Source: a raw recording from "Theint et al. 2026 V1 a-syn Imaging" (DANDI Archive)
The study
Lewy body dementias involve alpha-synuclein aggregates in cortical neurons and impaired visual perception. Thy1-jRGECO1a mice received alpha-synuclein pre-formed fibrils, which seed aggregates, or a control solution in primary visual cortex (V1), and were imaged awake through a cranial window over the following months.

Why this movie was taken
It is one of many recordings made to follow spontaneous and visually evoked activity, not chosen for what it shows. Mouse 323, awake and head-fixed, faces a black screen 6 months after injection; the file does not say which injection. Upper layers of V1. Left: jRGECO1a fluorescence, a red calcium indicator that brightens in neurons and their processes when they fire; it does not report aggregates. Right: same field, dF/F against each pixel's 30th percentile in this clip, 0% (black) to +65% (white), smoothed, dim pixels damped; faint flickering grain is photon noise. Pixels 1.1 µm; each panel about 0.4 mm wide. Excerpt of a longer recording: 150 frames, 0 to 59.6 s, 0.4 s apart, each averaging four raw frames taken at 10 Hz. Frames are rigidly aligned (shifts up to 10 raw pixels), but motion in depth remains; bleaching is uncorrected. No stimulus events are listed.

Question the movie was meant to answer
Which cells or processes, if any, change in brightness without visual stimulation, when, where and how strongly?

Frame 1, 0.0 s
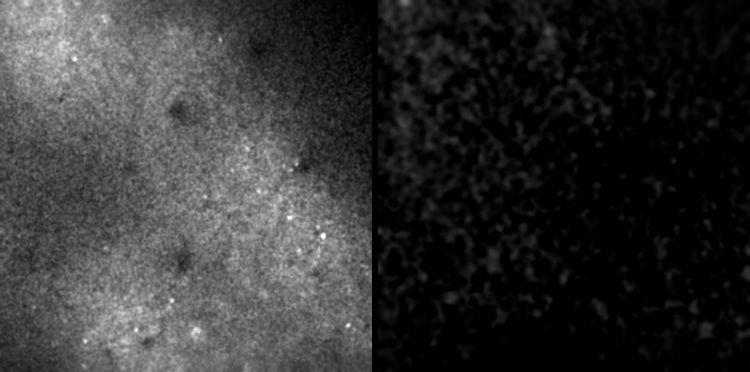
This is upper-layer V1 in an awake mouse: a felt of dendrites, axons and synapses, most of it finer than a 1.1 µm pixel. Thy1 drives jRGECO1a mainly in excitatory pyramidal neurons, whose apical dendrites typically branch in these layers. When a neuron fires, or a dendrite generates its own spike, calcium enters through voltage-gated channels and NMDA receptors and the indicator brightens within tens of milliseconds. In Thy1-jRGECO1a lines it then falls by half in about 110-180 ms (PMC6181368), so one 0.4 s frame blurs single spikes together but a brief burst should be largely gone a frame or two later. The recording asks what this network does on its own in front of a black screen, six months after an injection that may or may not have seeded alpha-synuclein.

At the start the tissue is near its quiet baseline. jRGECO1a forms a diffuse haze with few outlined cell bodies, so neuropil dominates the view. Round dark gaps are probably vessels in cross-section, and the dim corner may lie under a surface vessel. Small steady puncta could be bright processes, lipofuscin, or jRGECO1a stored in lysosomes, where this indicator is known to accumulate (PMC4846379). dF/F is only faint grain, slightly stronger toward the upper left.

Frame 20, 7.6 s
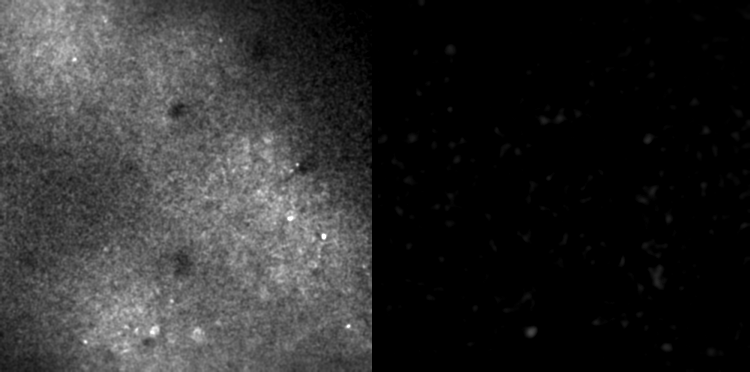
The network is active without a visual stimulus, in brief shared episodes. Neuropil jRGECO1a is raised on and off from 0.4 to 3.6 s, weakly around 5.2 s, then again at 6.8 s, with quiet at 4.0-4.4 s, 5.6 s and now. The 5.2 s rise is confined mostly to the lower half; that at 6.8 s is as strong in the upper left. This could reflect many axons and dendrites loading with calcium together; spontaneous neuropil signals in V1 are known to be coherent over at least 200 µm (PMC5519560). Some motion in depth may contribute.

Compact sites brighten above this background. They are about 10 µm across, wider than the steady puncta, so most are probably small somata. One site near the mid-right vessel is active at 1.2, 5.2 and 6.8 s, whereas the strongest sites in the lower-left cluster differ, so participation is selective. The strongest flares do not need a large neuropil rise: one below the mid-right vessel peaks at 3.2 s, and one at the right edge at 4.8 s. At 7.6 s a faint site in the lower left is all that remains.

A rounded profile beside that cluster, brightening modestly in the 1.2-1.6 and 5.2 s episodes, could also be a soma.

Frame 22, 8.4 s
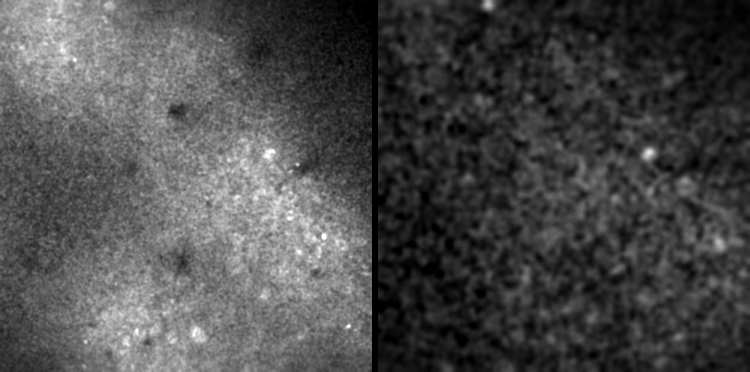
Another shared episode begins, the strongest so far, and it recruits nearly the whole field. Calcium in the neuropil is raised first in the lower right at 8.0 s, by about 5%, then by 8.4 s everywhere, averaging about 14% above baseline. That order could mean spread, but with two frames a single common input of uneven strength fits as well. Broad synaptic and dendritic drive is plausible. Arousal is one candidate, although nothing here reports it and, in darkness, excitatory V1 neurons were found largely unresponsive to running (PMC5030095).

Compact sites near the mid-right vessel stand out above this rise, with another at the upper edge. The strongest lies roughly 15-20 µm from the weaker site active at 8.0 s, so two neighbouring cells are active in successive frames. The lower-left site singled out at 7.6 s has faded.

Some small puncta and ring-like profiles near the mid-right look different from 8.0 s, so the tissue may have moved slightly in depth. The rest of the fine texture does not change detectably, however, so motion need not be the main cause.

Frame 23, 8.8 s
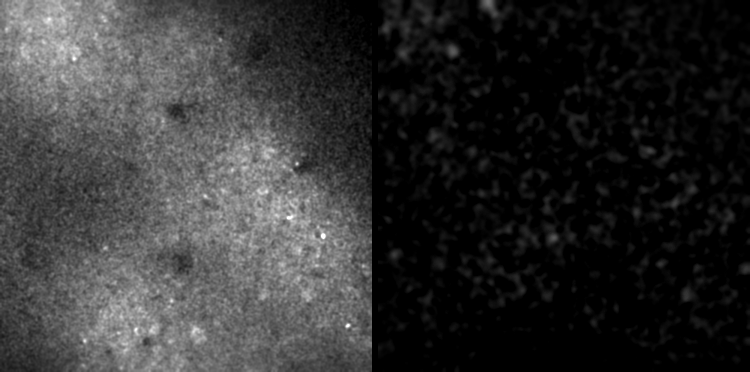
The episode ends almost as soon as it spread: within 0.4 s the neuropil signal collapses from about 14% above baseline to none across nearly the whole field. If the drive simply stopped, calcium extrusion and indicator decay could account for much of this, since in Thy1-jRGECO1a lines the signal halves in about 110-180 ms (PMC6181368) and only a tenth to a fifth would be left one frame later. The episode was therefore probably brief.

The strongest compact site near the mid-right vessel fades in the same step, as a short burst in a small soma would. The ring-like profiles there also weaken, which could be the same loss of calcium or a slight return of the tissue to its earlier depth. The overall texture is otherwise unchanged, so a depth shift is possible but not needed to explain the collapse. A uniform change in image brightness would also look like this.

The upper-edge site stays modestly raised and a neighbour in the upper-left neuropil brightens, so some local activity may continue there.

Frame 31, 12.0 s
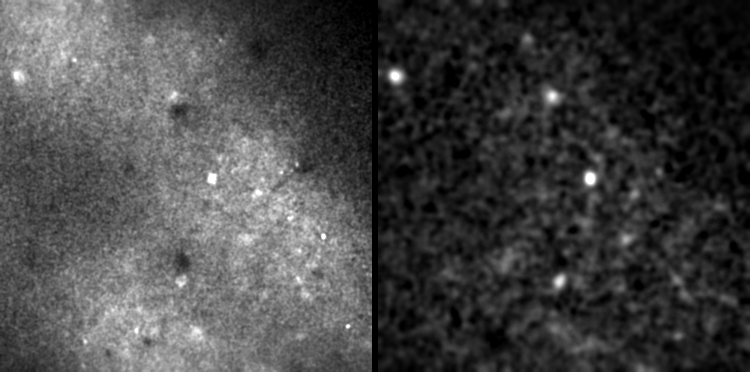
Several separate neurons now load with calcium almost together. At 12.0 s, jRGECO1a jumps at four compact sites: one at the far upper-left, one beside each of the two central vessels, and one midway between those vessels. They lie roughly 100 µm or more apart, on a neuropil rise of about 10%. Each is about 9-12 µm across, roughly twice the width of the steady puncta, so they are probably small somata rather than cut dendrites. Puncta and vessel gaps hold their places, so shared input or coincident bursts explain this better than a depth shift, though small motion remains possible.

The midway site was already raised at 11.6 s, so its activity built up first. Before this, a neuropil rise at 9.6 s, as large as the present one, came with a strong site toward the lower right that lasted into 10.0 s. A different site about 25 µm from the midway one was also active at 10.0-10.8 s.

The dip at 10.4 s is nearly equal across the whole field and looks like motion or an imaging change rather than network silence. After it, two other soma-sized profiles, one near the upper edge and one toward the lower right, step up and stay visible.

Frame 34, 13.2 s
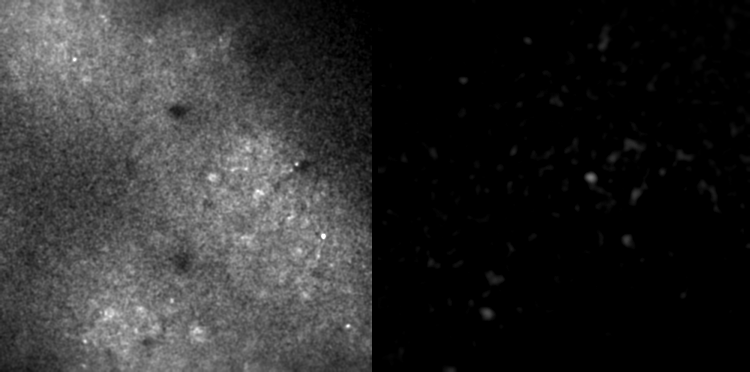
The co-active group clears its calcium at different rates while other sites take over. By 12.4 s jRGECO1a has fallen to less than half at the far upper-left site and has begun to fall beside both central vessels, the loss expected after a brief burst. The midway site stays near its peak through 12.8 s, at about 70-80% above baseline, then halves by now. Since the indicator itself halves within about 0.2 s, that neuron must have kept firing for most of a second. A site in the lower-right neuropil brightens at 12.4 s. One in the lower-left cluster, weaker then, flares strongly at 12.8 s. Activity therefore appears in separate neurons over about a second, either in loose sequence under shared drive or by independent firing.

At 13.2 s nearly the whole neuropil drops about 5% below baseline, and the lower-left site loses most of its signal. The vessel gaps keep their contrast and the fine texture is unchanged, so this drop could be calcium clearing, a field-wide brightness change or a small depth shift; the frames do not separate them.

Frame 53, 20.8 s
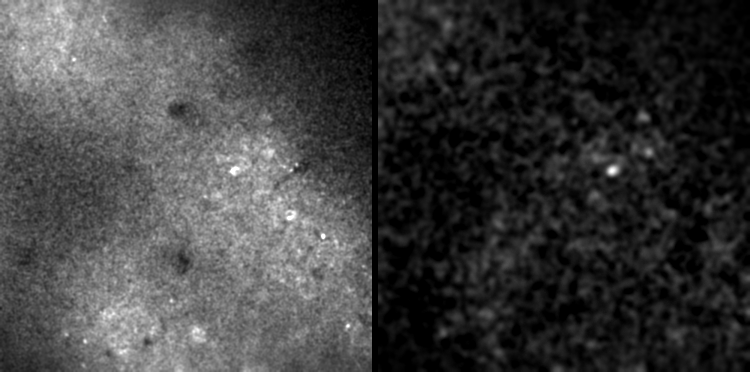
Firing keeps recurring in a few neurons above small neuropil swings. The site midway between the central vessels, almost spent by 13.6 s, reloads with calcium from 14.0 s, stays at about 70-80% above baseline from 14.8 to 16.0 s, fades by 17.2 s, then rises again at 18.8-19.2 s. Indicator decay cannot produce these rises, so this neuron probably fired in repeated bouts. The far upper-left site is active at 14.4-16.0, 17.6 and 19.2 s, and the lower-left site at 15.6 s and, most strongly, 17.6 s. At 20.0-20.4 s a cluster of central sites, 20-45 µm apart, is active together; by 20.8 s one of these, about 25 µm from the midway site, is the strongest, while the midway site is quiet.

The active lower-left site appears as a ring, which favours a small soma with an indicator-poor nucleus over a cut dendrite. A similar ring near the mid-right stands out at 20.8 s with little dF/F, so it may not be firing.

The two profiles that stepped up near 11 s stay visible through most of this interval. Sustained firing could do this, but tissue resting at a slightly different depth is simpler. Neuropil rises are modest, about 5-7%, at 15.6, 18.8-19.2 and 20.8 s.

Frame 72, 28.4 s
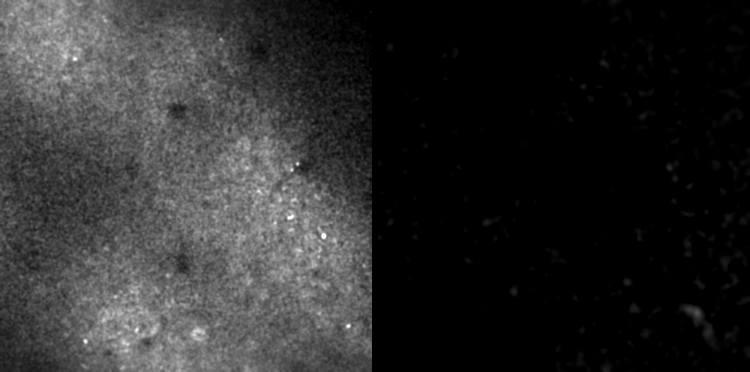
Activity passes between small groups of neurons while the neuropil swings several times, then most of the field falls quiet. Neuropil jRGECO1a rises by about 8-9% at 21.6, 23.6 and 26.8 s, with dips between. At 21.6-22.0 s several separate sites load with calcium, the strongest toward the lower right, others at the upper edge and far upper-left. The central site that was strongest at 20.8 s is raised again at 21.6 and 22.8-23.2 s alongside its neighbours. The site beside the lower central vessel, also active at 12.0 s, builds from 24.0 s, peaks near 80% at 24.4 s and is largely clear by 25.2 s. A single central site follows at 26.0 s and an upper one is active at 26.8-27.2 s, so firing does not need a shared rise.

Between 23.2 and 24.0 s the central sites and the two profiles that had stood out since about 11 s fade together. Such widely spaced, joint disappearance suggests that the tissue returned to its earlier depth.

By 28.4 s jRGECO1a is at or below baseline nearly everywhere, through weaker drive, a field-wide brightness change or both. The faint curved streak in the lower right could be a dendrite filling with calcium, or one moved into the plane.

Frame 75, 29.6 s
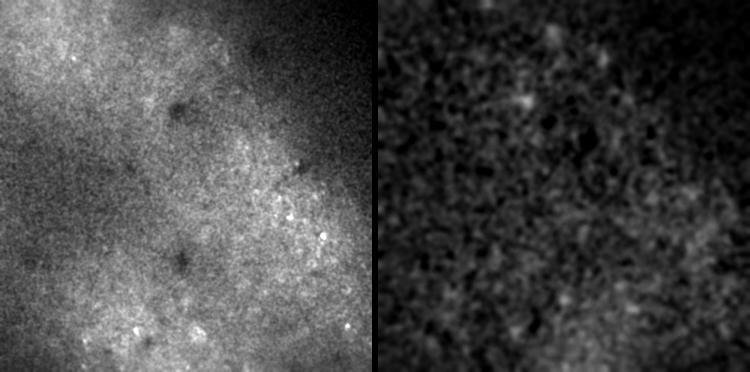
The network comes out of its quiet spell into a modest shared rise, with only a few elements firing clearly above it. Most neuropil stays at or below baseline through 28.8 s, with the first faint recovery at the lower edge. jRGECO1a then rises nearly everywhere by 29.2 s and a little further by 29.6 s, most strongly in the lower and lower-right neuropil. Returning synaptic drive could load many fine processes together like this. However, the paired puncta near the mid-right vessel fade over the same interval while other puncta sharpen, so a depth shift probably causes part of the abrupt step.

Compact activity is sparser and more convincing: an upper site brightens at 29.2 s and stays raised, then two others join by 29.6 s, one beside the upper central vessel, which itself holds its place. These are probably separate dendrites or small somata.

The lower-right streak of 28.4 s is gone one frame later, so motion now seems at least as likely as dendritic calcium.

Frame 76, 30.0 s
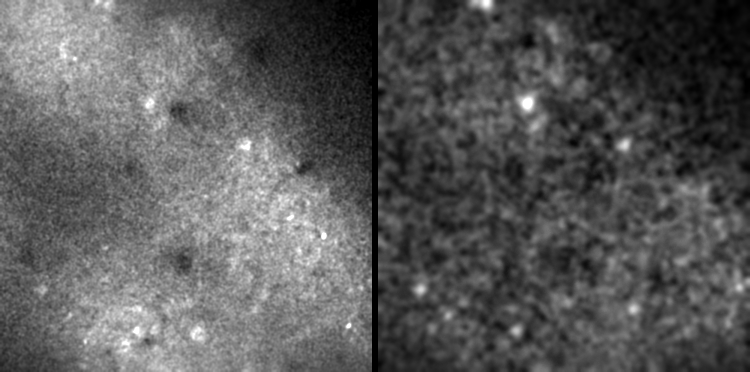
The shared rise sharpens into a near-synchronous burst of widely spaced elements, about as strong as the co-active group at 12.0 s. Within one frame, jRGECO1a climbs steeply beside the upper central vessel and at the upper edge. Both were already raised at 29.6 s, which favours calcium building up through repeated firing. A third site, between the upper central and mid-right vessels, appears with little warning, along with weaker ones at the far lower left and along the lower field. The main three lie roughly 100 µm or more apart, so common synaptic input probably recruits separate neurons. A fainter patch about 25-30 µm from the site beside the upper vessel could be a neighbour or part of the same cell.

Neuropil rises too, to about 20% above baseline in every part of the field, the largest shared rise so far. Rings return near the mid-right vessel while puncta there weaken, and the fine texture no longer matches the earlier half-minute as closely, so a depth shift may inflate this rise and expose some of the sudden sites. The upper site active since 29.2 s does not join in but fades.

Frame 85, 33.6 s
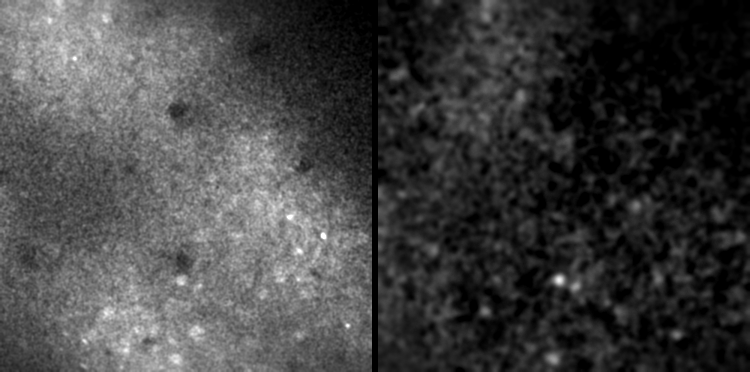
The synchronous burst fades, but the network does not fall quiet: neuropil jRGECO1a stays about 14-19% above baseline from 30.0 to 33.2 s, a sustained rise quite unlike the single-frame swings before it. It halves only now. The site beside the upper central vessel declines over about a second and sinks toward the level of its surroundings by 31.2 s, much slower than indicator decay, so that neuron probably kept firing. A neighbour about 40 µm away peaks at 30.4 s.

Firing then spreads through the lower field. A site at the lower edge loads from 31.6 s to roughly twice its baseline at 32.0 s, the strongest response so far, and lasts into 32.8 s. Others light up near the lower-left cluster, in the lower right and near the mid-right puncta, where the active site changes to one about 45 µm away at 32.4 s. At 33.2 s three far-apart cells are active together: far upper-left, beside the lower vessel, and a second lower-edge soma nearly 80 µm from the first. By 33.6 s two sites about 20 µm apart remain beside the lower vessel.

The fine texture shifts briefly at 30.8 and 32.8 s, so brain motion accompanies this raised period and probably exaggerates parts of it.

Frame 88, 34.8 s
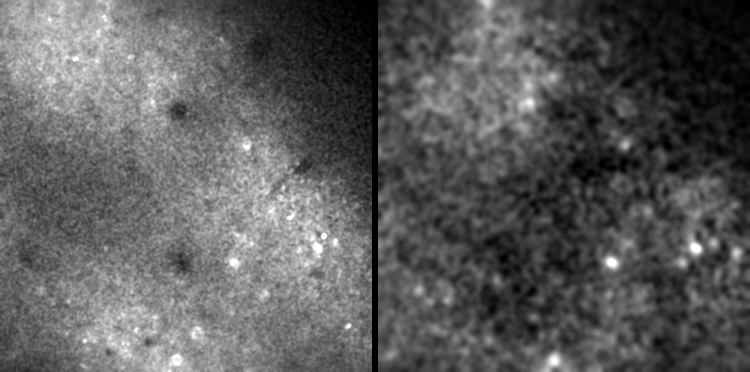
The raised activity is interrupted by a one-frame dip and then returns at full strength. At 34.0 s neuropil jRGECO1a falls to baseline across the central, lower and right-hand tissue, stays slightly raised in the upper left, and the pair beside the lower vessel nearly vanishes. Calcium clearance, motion or an imaging change could each contribute to such a broad, brief loss.

Neuropil recovers to about 11% by 34.4 s and 21% by 34.8 s, reaching 30% in the upper left. The site near the upper central vessel, active at 30.0 s, brightens over both frames while the vessel holds its place, favouring calcium building up through repeated firing. A far lower-left site flares at 34.4 s and stays raised.

By 34.8 s two strong sites about 100 µm apart appear in the right-hand neuropil, and the second lower-edge soma, active at 33.2-33.6 s, brightens again as a ring. Shared drive could recruit them together. However, rings and a dark streak emerge near the mid-right vessel and the fine texture changes sharply at 34.4 s, so the tissue probably moved as well, and some profiles may have entered the plane.

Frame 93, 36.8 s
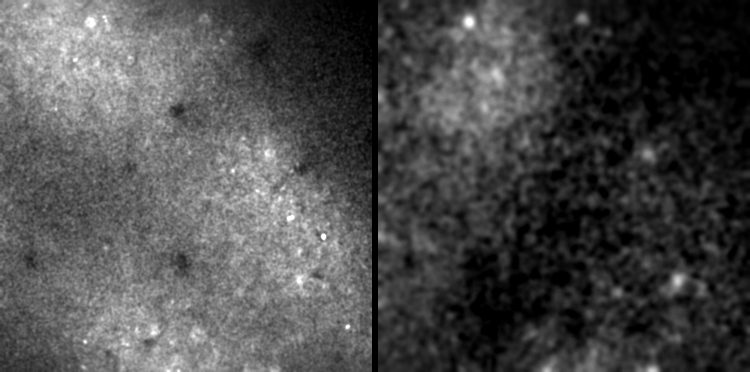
Neuropil calcium reaches its highest level yet, and firing moves from the right-hand neuropil to the upper left. At 35.2 s jRGECO1a averages about 23% above baseline, and 35% in the upper left, and stays near 18-20% until 36.4 s. The right-hand pair of 34.8 s fades over two frames, as a neighbour about 25 µm from one of them briefly brightens, consistent with calcium clearance in one and firing in the next.

At 35.2 s the site beside the upper central vessel strengthens, while others flare at the upper edge and farther left. The vessel and upper-edge sites stay strong until 36.0 s; with an indicator that halves in under 0.2 s, this means continued spiking. A ring-like profile, probably a small soma, is strong only at 35.6 s. Two lower-edge sites follow at 36.4 s, and a rounded upper-left profile at 36.4-36.8 s.

By 36.8 s the neuropil has eased to about 10% in most central and right-hand tissue but remains near 28% in the upper left. A uniform imaging change cannot explain that contrast; regional drive could, though the fine texture also changed around 35-36 s, so uneven depth motion or tilt remains possible.

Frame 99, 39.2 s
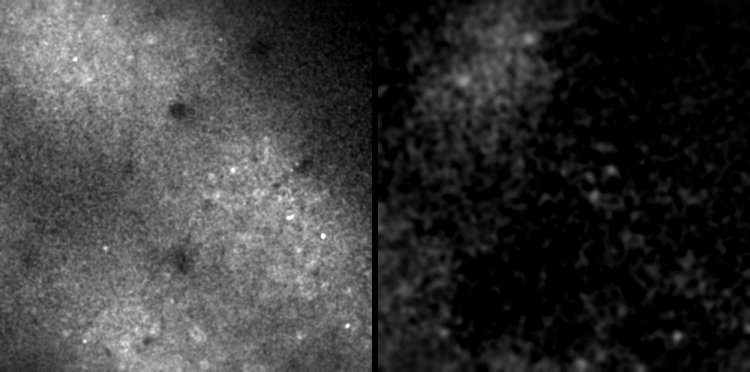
The long raised period continues with one more co-active episode, then sinks almost to baseline. The rounded upper-left profile and the lower-right site fade by 37.2 s as neuropil falls to about 9%. Neuropil then climbs again to 14% at 38.0 s. A mid-right site loads from 37.6 s and is strong at 38.0-38.4 s, together with a small, partly ring-like upper-left profile more than 150 µm away. Shared input could recruit both, and their persistence favours repeated spikes. Both fall by about half at 38.8 s, while a site below and to the right of the lower central vessel, appearing at 38.4 s, stays bright one frame longer.

Several other profiles, including the two that stood out from about 11 to 23 s, step up together around 37 s and stay visible. Because they are far apart and change as a set, the tissue has probably settled back at that earlier depth; joint sustained firing is the alternative. The mid-right site is one of this set, so its flare is a calcium signal on top of a better view of the cell.

By 39.2 s neuropil is near baseline over the central and right-hand tissue and about 15% above it in the upper left, as at 36.8 s, so either regional drive or tilt persists there.

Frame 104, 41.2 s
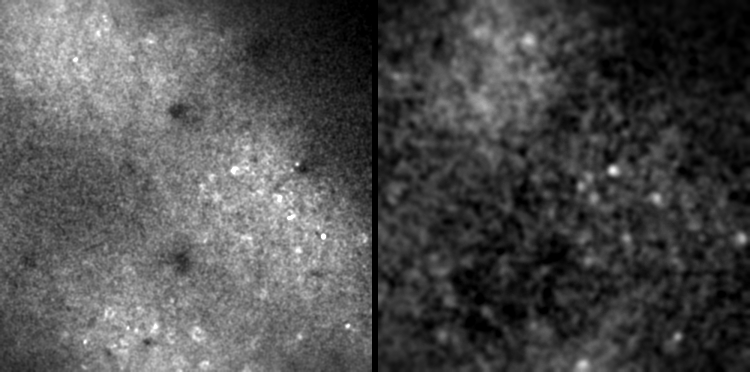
The dip reaches its low point at 39.6 s, with neuropil at baseline outside the upper left, then recovers over about a second into a shared rise of about 14% in which separate neurons fire in turn. A lower-left site is faintly raised at 40.0 s, flares at 40.4 s as neuropil calcium returns across most of the field, and is gone by 40.8 s, as expected of a brief burst given how fast this indicator decays.

Three mid-right sites, about 35-75 µm apart, then load with calcium at 40.8 s. By 41.2 s two have weakened a little, while the one that was strong at 38.0 s holds, favouring repeated spikes; it now looks like part of a rounded profile, probably a small soma. Another mid-right site, weakly active at 40.0 s, brightens again.

The upper left stays about 12% above baseline even in the dip and climbs to 26% by 41.2 s. It has been the most raised region since about 34 s, so this is not a passing flicker. Regional drive remains possible, but the profiles exposed since about 37 s are still visible, so the tissue may simply be held at a different depth or tilt.

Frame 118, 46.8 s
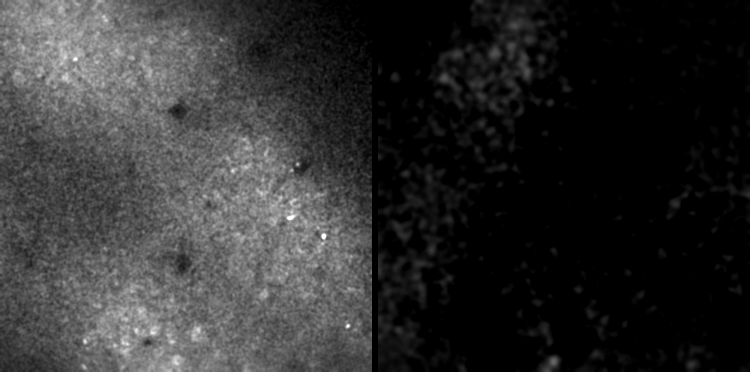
The network sustains about three more seconds of recurrent firing, then loses its long raised state. After a partial dip at 42.0-42.8 s, neuropil calcium recovers to about 13-17% from 43.2 to 46.0 s, and about 30% in the upper left. A lower-edge soma flares at 43.2 s, weakens by 44.4 s and strengthens at 44.8 s, which decay alone cannot explain. It lies about 30 µm from the lower-edge ring active at 33.2-34.8 s, which itself flares at 43.6 s, so two neighbouring cells are involved.

The mid-right site that was strong at 38.0 s fades at 42.0-42.4 s, reloads by 42.8-43.2 s and stays high from 44.0 to 45.2 s. As it wanes, a site about 35 µm away is the strongest there at 45.6-46.0 s. Three lower-right sites light together at 44.0 s; one stays strong through 44.8 s while another fades sooner, suggesting brief shared drive with different spike counts. The far upper-left is active at 43.2 and 46.0 s.

Between 46.0 and 46.8 s neuropil drops below baseline everywhere but the upper left, and the widely spaced profiles exposed since about 37 s vanish with it. That joint loss suggests the tissue moved back in depth as the raised state ended, so clearance and displacement cannot be separated here.

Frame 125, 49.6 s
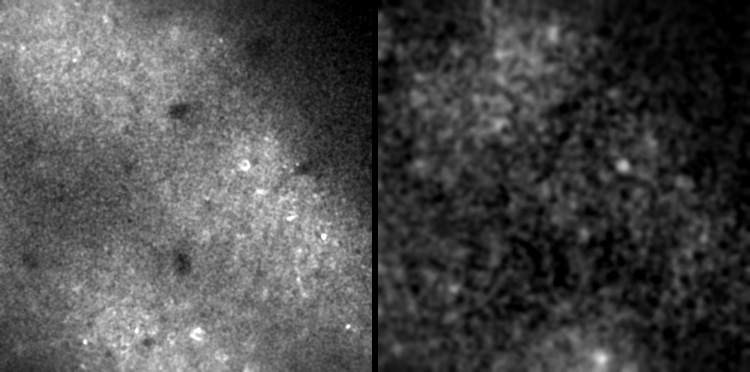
The network climbs unevenly out of its trough. Neuropil recovers briefly to about 6% at 47.6 s, then falls to its deepest point in the clip so far except 10.4 s, about 10% below baseline at 48.4 s, for one frame and across nearly the whole field. It rebounds 12% in the next frame and rises on to 13% at 49.6 s, strongest in the upper left. The later climb suits accumulating synaptic drive, but the sudden, field-wide dip and rebound look more like an imaging change or brief motion.

At 47.6 s a site around one of the steady mid-right puncta brightens, about 85 µm from the mid-right soma that was active until 46.0 s, along with the ring-shaped lower-edge soma of 33.2-34.8 s. Two upper sites stay raised from 48.8 to 49.6 s, suggesting repeated spikes; a lower-left site does so at 49.2-49.6 s. At 49.6 s another lower-edge site, about 55 µm from that soma, lights up amid raised neuropil.

A sharp mid-right ring also appears at 49.6 s with strong dF/F. A faint crescent of it was already visible at 49.2 s, so this soma lay partly in the plane before; it could be firing, moving further in, or both. A thin process emerges in the lower right in the same frame.

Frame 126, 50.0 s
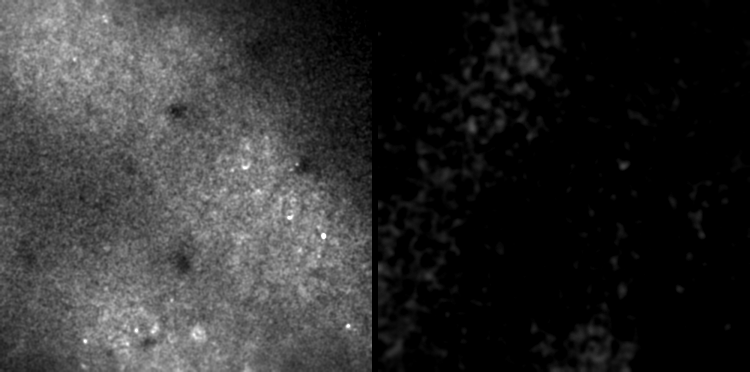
The shared rise that built over the last second is lost in a single 0.4 s step, leaving neuropil calcium about 5% below baseline in central and right-hand tissue and barely above it in the upper left. Because jRGECO1a in Thy1 lines halves in about 110-180 ms (PMC6181368), an abrupt end to synaptic drive could account for most of this fall; the small undershoot may come from a field-wide brightness change or slight motion.

The sharp mid-right ring shrinks to a crescent at the same place, with only a weak dF/F remnant. The same crescent was there before the ring brightened, and the fine texture of the surrounding tissue does not change detectably in this step, so a brief burst in this soma followed by clearance fits at least as well as a passage through the plane. The loss of the thin lower-right process leaves motion possible.

The upper-edge, lower-left and lower-edge sites lose their compact signals in the same frame, again as expected if firing stopped. One field-wide event thus ends as it began, within a frame or two, in neuropil and cells alike.

